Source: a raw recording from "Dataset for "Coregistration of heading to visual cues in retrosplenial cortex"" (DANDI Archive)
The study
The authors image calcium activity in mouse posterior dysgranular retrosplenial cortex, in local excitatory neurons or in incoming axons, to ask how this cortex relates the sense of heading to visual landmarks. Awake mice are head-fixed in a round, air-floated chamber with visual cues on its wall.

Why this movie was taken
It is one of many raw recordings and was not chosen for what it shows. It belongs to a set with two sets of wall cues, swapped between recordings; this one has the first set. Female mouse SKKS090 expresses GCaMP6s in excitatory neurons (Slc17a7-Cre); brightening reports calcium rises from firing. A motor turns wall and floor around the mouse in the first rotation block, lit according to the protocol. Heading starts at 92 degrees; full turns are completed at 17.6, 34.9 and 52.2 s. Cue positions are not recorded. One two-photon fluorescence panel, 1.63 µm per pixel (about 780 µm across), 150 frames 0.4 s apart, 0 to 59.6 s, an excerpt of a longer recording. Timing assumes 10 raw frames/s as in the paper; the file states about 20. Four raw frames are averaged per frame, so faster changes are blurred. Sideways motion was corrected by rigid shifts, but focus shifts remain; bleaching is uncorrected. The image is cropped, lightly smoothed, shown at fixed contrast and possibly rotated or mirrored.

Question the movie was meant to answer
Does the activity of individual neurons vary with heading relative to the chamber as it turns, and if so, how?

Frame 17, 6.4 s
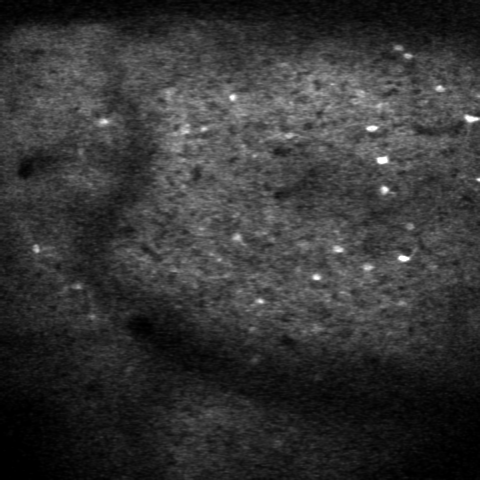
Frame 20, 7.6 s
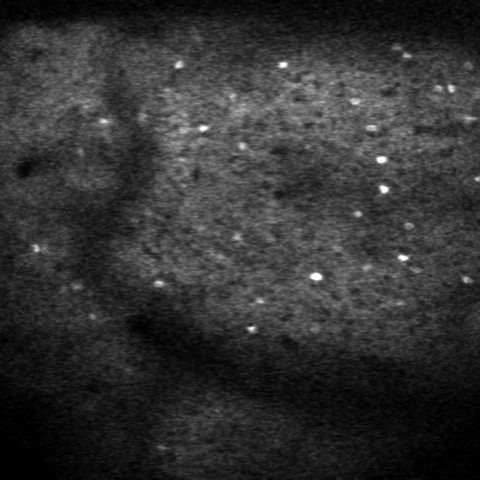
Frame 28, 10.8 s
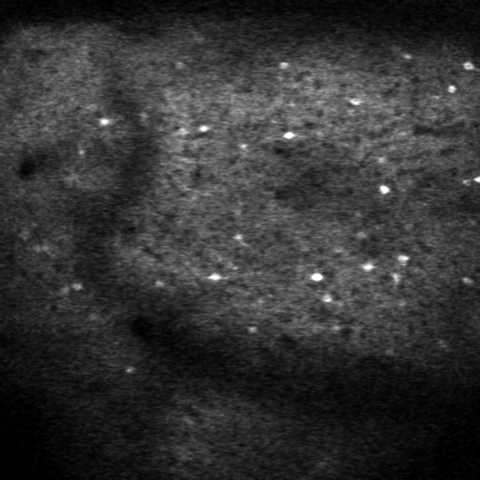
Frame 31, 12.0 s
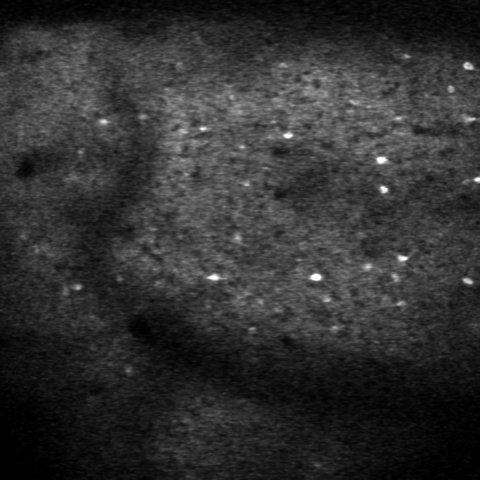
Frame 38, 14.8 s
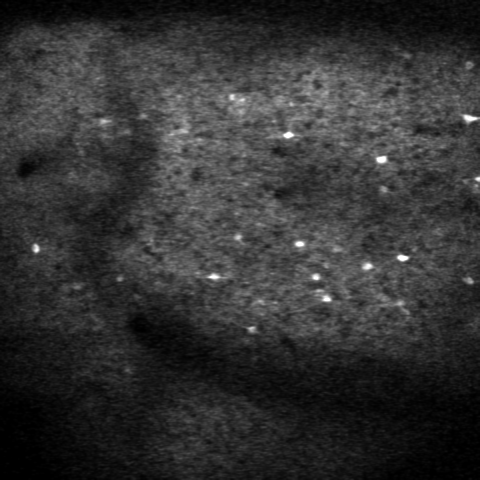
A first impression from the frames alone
One dim, ring-shaped neuron fires once per chamber turn at nearly the same heading on all four passes. This soma brightens near 6.8, 24.4, 42.0 and 59.2 s, at headings of about 232, 236, 242 and 238 degrees, and is mostly dark in between. According to the notes, about 0.14% of random turn shifts align the first three passes as well, and the fourth pass was an independent repeat. Most of its neighbours show no repeat. A landmark-linked heading response is the natural reading, since the fixed head gets little vestibular drive. A floor feature, motor sound or behaviour locked to chamber angle could also produce it.

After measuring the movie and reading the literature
A brain cell fires once per chamber turn
While a patterned chamber turned around a mouse whose head was held still, one of 149 detected cells in a navigation area of its brain gave its strongest response at nearly the same point of all four passes, which is the kind of cell the original study set out to describe.

One of 149 detected cells in this field peaks at nearly the same chamber heading on 4 of 4 passes. It is a small ring-shaped soma about 53 µm from the process-bearing cell. With local background removed, its calcium signal peaks at 233, 244, 242 and 237 deg, 14 to 22 SD above its quiet stretch, whatever soma or background radius is used. Because calcium lags firing, the half-rise headings, 208 to 224 deg, say better when firing begins. It is not silent elsewhere: weaker events occur, most clearly at 27.2 s, so 'once per turn' is a simplification.

The evidence against chance is good but limited. The cell is the most repeatable of 149 over three turns (p = 0.0014), with a familywise p of 0.007 that stays at 0.006 to 0.017 after deconvolution. A per-cell false discovery rate is only 0.21. The fourth pass agrees, but on its own gives p of about 0.06, and after deconvolution 2 or 3 other cells match their own fourth turn better. The field as a whole shows no turn-locked code in this minute.

Could image processing have made it? Averaging four raw frames and rigid alignment smear timing by about 0.4 s, roughly 8 deg, and cannot create peaks 17 s apart. The signal is one compact soma and does not follow brightness or remaining sideways shift. Axial motion is tested only indirectly. The excerpt does limit the count to four passes and ends two frames after the last peak.

The cell itself could be checked in no other movie; in rec_16005662 it lies about 6 px outside the crop. A cell of this kind beyond chance appears in 2 of 5 other movies, clear in rec_16005626 and scattered in rec_16005666, and in none of the other 3.

Seen: a response locked to chamber angle. Untested: its cause. The natural reading is a heading-tuned retrosplenial neuron, which is the source paper's stated result in about 14% of cells, with the Fig. 1G caption describing one such neuron. That a landmark drives it is compatible but not shown. The paper uses darkness, symmetric cues and wall-only rotation to tell heading, landmark and alignment cells apart, and this single lit clip has none of these. A visual response to one wall pattern, or behaviour tied to chamber angle, would look the same.

It is an ordinary example of what the recording was made to show; nothing new is left beyond this one cell.

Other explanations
1) A visual response to one of the four wall patterns passing a receptive field: about 35%, a sub-case of the above (the paper would still count such a cell as heading-selective or landmark). For: lit block, about 45 deg half-width, four different quadrant patterns. Against: nothing in this clip; the paper argues against it for its population because preferred headings tile the chamber.
2) Behaviour, floor texture, odour or motor sound locked to chamber angle: about 12%. For: the mouse walks with the floor and no behaviour trace is given. Against: no common turn-locked activity, and 9 to 14 cells are active at the four events against a mean of 11.5, which would miss a cause acting on one cell.
3) Chance alignment of a sporadically active cell picked from 149: about 7%. For: q = 0.21, fourth turn p about 0.06, no population repeat, and 3 of 149 cells align within 20 deg against 1.4 expected. Against: familywise p 0.006 to 0.017.
4) Axial motion, light leak or neuropil: about 1%. Against: checks. The axial test is indirect.

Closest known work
Nearest: PMC10082791 (opened), same preparation, dataset and phenomenon; it uses deconvolved spikes, more turns and formal selection. Nothing is left as new except the identity of this one cell. PMC10932540 (passages opened): 12% of retrosplenial units are head direction cells in freely moving mice; the head moves there. PMC7064342 (passages opened): landmark-anchored retrosplenial neurons in head-fixed virtual reality; linear track, not heading. PMC8823706 (passages opened): retrosplenial angular head velocity; codes turning rather than heading. PMC6124005 (abstract only): rat retrosplenial and postsubicular head direction cells in landmark discrimination.

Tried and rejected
Light leak or cue brightness: darkest pixels and whole frame do not repeat by turn. Sideways shift: a check returned all zeros and is void; redone with a working control in a check. Axial motion: only indirect proxies. Population event: number of active cells is ordinary at the four events. Same-cell test in rec_16005662: outside the crop. A check's printed headings were wrong through a unit mistake and were redone in a check. A check failed on rec_16005666, redone with fewer bins in a check. The fade was not pursued as a finding: one cell, four passes; the median turn maximum over all cells also falls slightly (515, 465, 456 units).

